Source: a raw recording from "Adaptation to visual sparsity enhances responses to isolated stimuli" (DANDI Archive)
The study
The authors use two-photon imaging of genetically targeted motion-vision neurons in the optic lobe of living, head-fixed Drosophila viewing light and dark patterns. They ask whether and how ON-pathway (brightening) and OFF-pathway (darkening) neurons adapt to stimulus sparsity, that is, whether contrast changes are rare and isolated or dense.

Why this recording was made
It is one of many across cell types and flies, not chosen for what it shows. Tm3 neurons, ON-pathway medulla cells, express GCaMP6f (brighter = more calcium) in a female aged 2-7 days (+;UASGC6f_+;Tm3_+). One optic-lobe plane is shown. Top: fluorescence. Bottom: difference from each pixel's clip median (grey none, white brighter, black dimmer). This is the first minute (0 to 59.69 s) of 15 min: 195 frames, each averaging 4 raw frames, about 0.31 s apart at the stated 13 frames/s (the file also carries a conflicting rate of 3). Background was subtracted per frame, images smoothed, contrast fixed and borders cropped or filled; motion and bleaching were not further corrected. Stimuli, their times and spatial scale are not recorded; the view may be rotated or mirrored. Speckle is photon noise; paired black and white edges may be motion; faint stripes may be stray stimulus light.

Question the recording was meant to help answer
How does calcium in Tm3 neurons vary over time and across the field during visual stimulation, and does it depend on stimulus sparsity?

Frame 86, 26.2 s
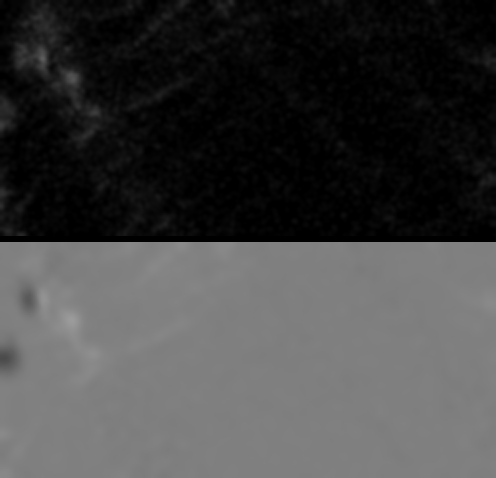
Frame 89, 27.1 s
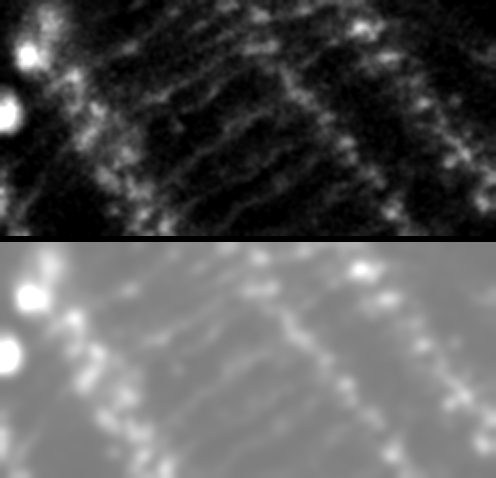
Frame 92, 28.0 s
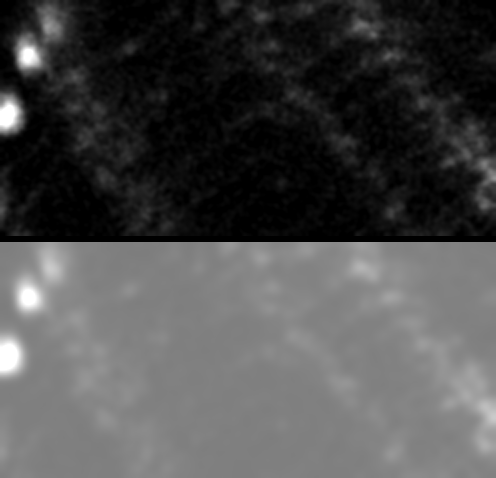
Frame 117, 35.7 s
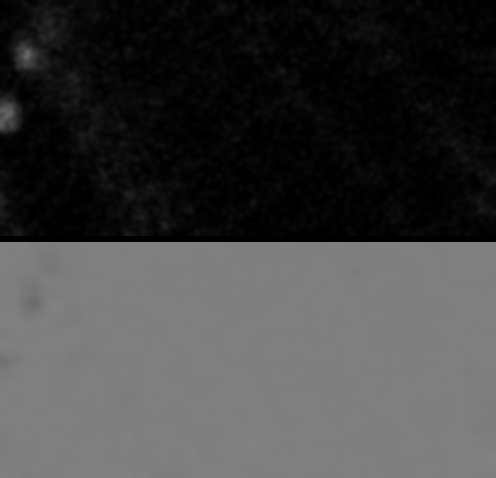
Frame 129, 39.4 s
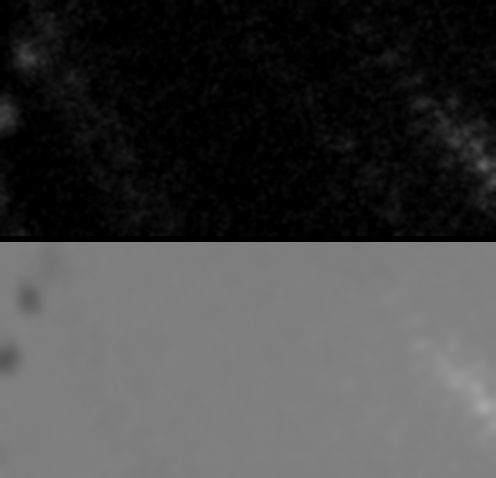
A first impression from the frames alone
The four late responses fit a hidden grid of about 4.3 s with silent slots, possibly interleaved OFF edges. Onsets noted at 26.2, 39.4, 48.0 and 56.6 s are 43, 28 and 28 frames apart, close to 3:2:2 multiples of about 14 frames. On that grid Tm3 responds in slots 1, 4, 6 and 8 and is silent near 30.5, 35, 43.5 and 52 s. The responding slots start at different places: distal first, farthest band first, and opposite ends of the middle and farthest bands. This would fit eight epochs, four bright edges in four directions and four dark edges that an ON cell ignores. If so, the silences are stimulus epochs rather than rest, and could be searched for inhibition. The stimulus is unrecorded, onset time also depends on edge entry point, and four events can fit a grid by chance.

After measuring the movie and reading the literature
Late Tm3 responses are sweeps; silences probably rest
The four late bursts in these brightness-sensing fly neurons look like replies to four scripted moving light patterns, and the quiet times thought to hide dark patterns look like blank gaps in the one neighbouring recording where screen light could be measured.

What could not be tested comes first. There is no stimulus log, the main fly's own leaked screen light is too faint to read, and no OFF cell is known to share its clock. What was on screen in its silent slots is therefore inferred.

Tm3 cells report brightening. This fly answers seven flashes, then gives four larger responses from 26.2, 39.5, 48.2 and 56.5 s. The reader saw 3:2:2 multiples of about 4.3 s and proposed dark edges in the missing slots.

The timing is real. Random intervals fit a free period this well 11% of the time, but it also holds in the mean of three flies, and with a 23.2 s anchor 12 of 12 ON-cell onsets fall in slots 1, 4, 6 and 8. Onsets alone do not reject a grid. The first two responses cross the field in opposite orders (r -0.82) while a flash is nearly synchronous, so moving stimuli are likely.

The script is shared: 2 of 2 other first-minute ON-cell movies show the train and four late responses in the same order.

The decisive measurement comes from one movie. In Mi1, background noise follows screen light, switching off within a frame after flashes. It shows light at 23.7-30.2, 36.3-43.7, 45.8-51.1 and 52.9-58.8 s. All 4 windows are longer than 4.3 s, 3 of 3 gaps return to rest, and at no anchor tested are all four 'silent' slots unlit. The first two windows are mirror images in time, as for opposite directions. So the responses fit four sweeps with blank gaps, rather than eight equal epochs.

L3 neurons signal darkening (established). In one L3 movie events recur at 39.4 s, and 0 of 4 onsets fall in the silent slots for anchors 23.2-25.2 s, though not for every anchor. This evidence is mixed: L3 timing matches the two Tm3 flies (p 0.005, 0.024) but not Mi1 (p 0.50), and its sweep order matches Tm3 669 in 6 of 6 signs but the main fly in only 3 of 6. It may have been shown dark sweeps.

Averaging, background subtraction and the one-minute excerpt limit timing and hide uniform light, but cannot make these bursts.

The best explanation, at about 75%, is a routine opening probe with blank gaps. Darkening inside the second half of a light window, or on an already dim screen, is not excluded. The nearest opened paper, PMC6845231, already shows Tm3 selective for light ON. Nothing biological is left as new. The source paper was not found.

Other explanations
1. Separate dark-edge epochs in slots 2, 3, 5 and 7 (reader). For: 3:2:2 onsets in three flies. Against: at no tested anchor are all four slots free of light in Mi1; only slot 2 or slot 3 is ever fully blank; L3 recurs at 39.4 s, not 34.7 s; 0 of 4 L3 onsets there at anchors 23.2-25.2 s. About 5%.
2. Each sweep carries its own darkening, for example a light bar's trailing edge, or a light edge then erased by a dark edge, so the slot after each response holds the OFF part. For: each Mi1 light window rises and falls; L3 lies near ON times. Against: the full blank gaps still need no stimulus; untested in the main fly. About 10% for a true dark-edge epoch; a trailing edge is compatible with the best explanation.
3. Dark sweeps on an already dim screen, invisible to the stray-light test. For: Mi1's resting screen level is unknown. Against: L3 flat near 34.8 and 52 s, if it shares the clock. About 8%.
4. Chance, spontaneous activity, motion or focus. Against: repeated in 3 of 3 ON-cell movies, ordered spread with a synchronous flash control. About 2%.

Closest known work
Nearest: PMC6845231 (opened): Mi1 and Tm3 calcium rises selectively to light ON. Same: cells and ON selectivity. Differs: 5 s full-field flashes; this script was not seen in the passages read.
PMC8967382 (opened): L3 gives sustained responses to darkness; moving ON edges are separated by dark interstimulus intervals. Same: sustained L3 signal, blank gaps between edges. Differs: stimulus set and timing.
PMC8371135 (opened): Tm9 receptive fields mapped with horizontal and vertical ON and OFF bars. Differs: flickering bars, OFF cell.
Left as new biologically: nothing; what remains is an inferred stimulus script.

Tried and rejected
Stray light in the main movie: noise rises about 5-6% before A, B and D, not before C, but equally near 30.5 and 52 s (1.536 and 1.556 against 1.467 at rest), so it does not discriminate; only 34.8 s is clean (1.469). Tm3 669: too much movement, inconsistent signs. Block-wise slot test: insensitive. Opposed-sweep midpoints: A/B 33.2, 33.2 and 33.8 s in two Tm3 flies and L3, but 30.8 in Mi1; C/D 52.9, 51.3, 49.9, 52.0 s, not constant. Mean-trace correlation with L3 at zero shift: 0.57 (main), 0.01 (Tm3 669), 0.20 (Mi1). L3 'ON-slot' window at 48.1 s gave zero rise because its event began earlier, at 46.5 s; slot 43.5 has a 3.3-unit range but only 0.9 net rise. C and D light shapes in Mi1 are not clear mirrors (rise/fall 0.8/1.8 and 1.5/2.8 s). Later clips peak at 4.2-4.5 s in spectrum but lag-4.3 s autocorrelation is only 0.06-0.09.

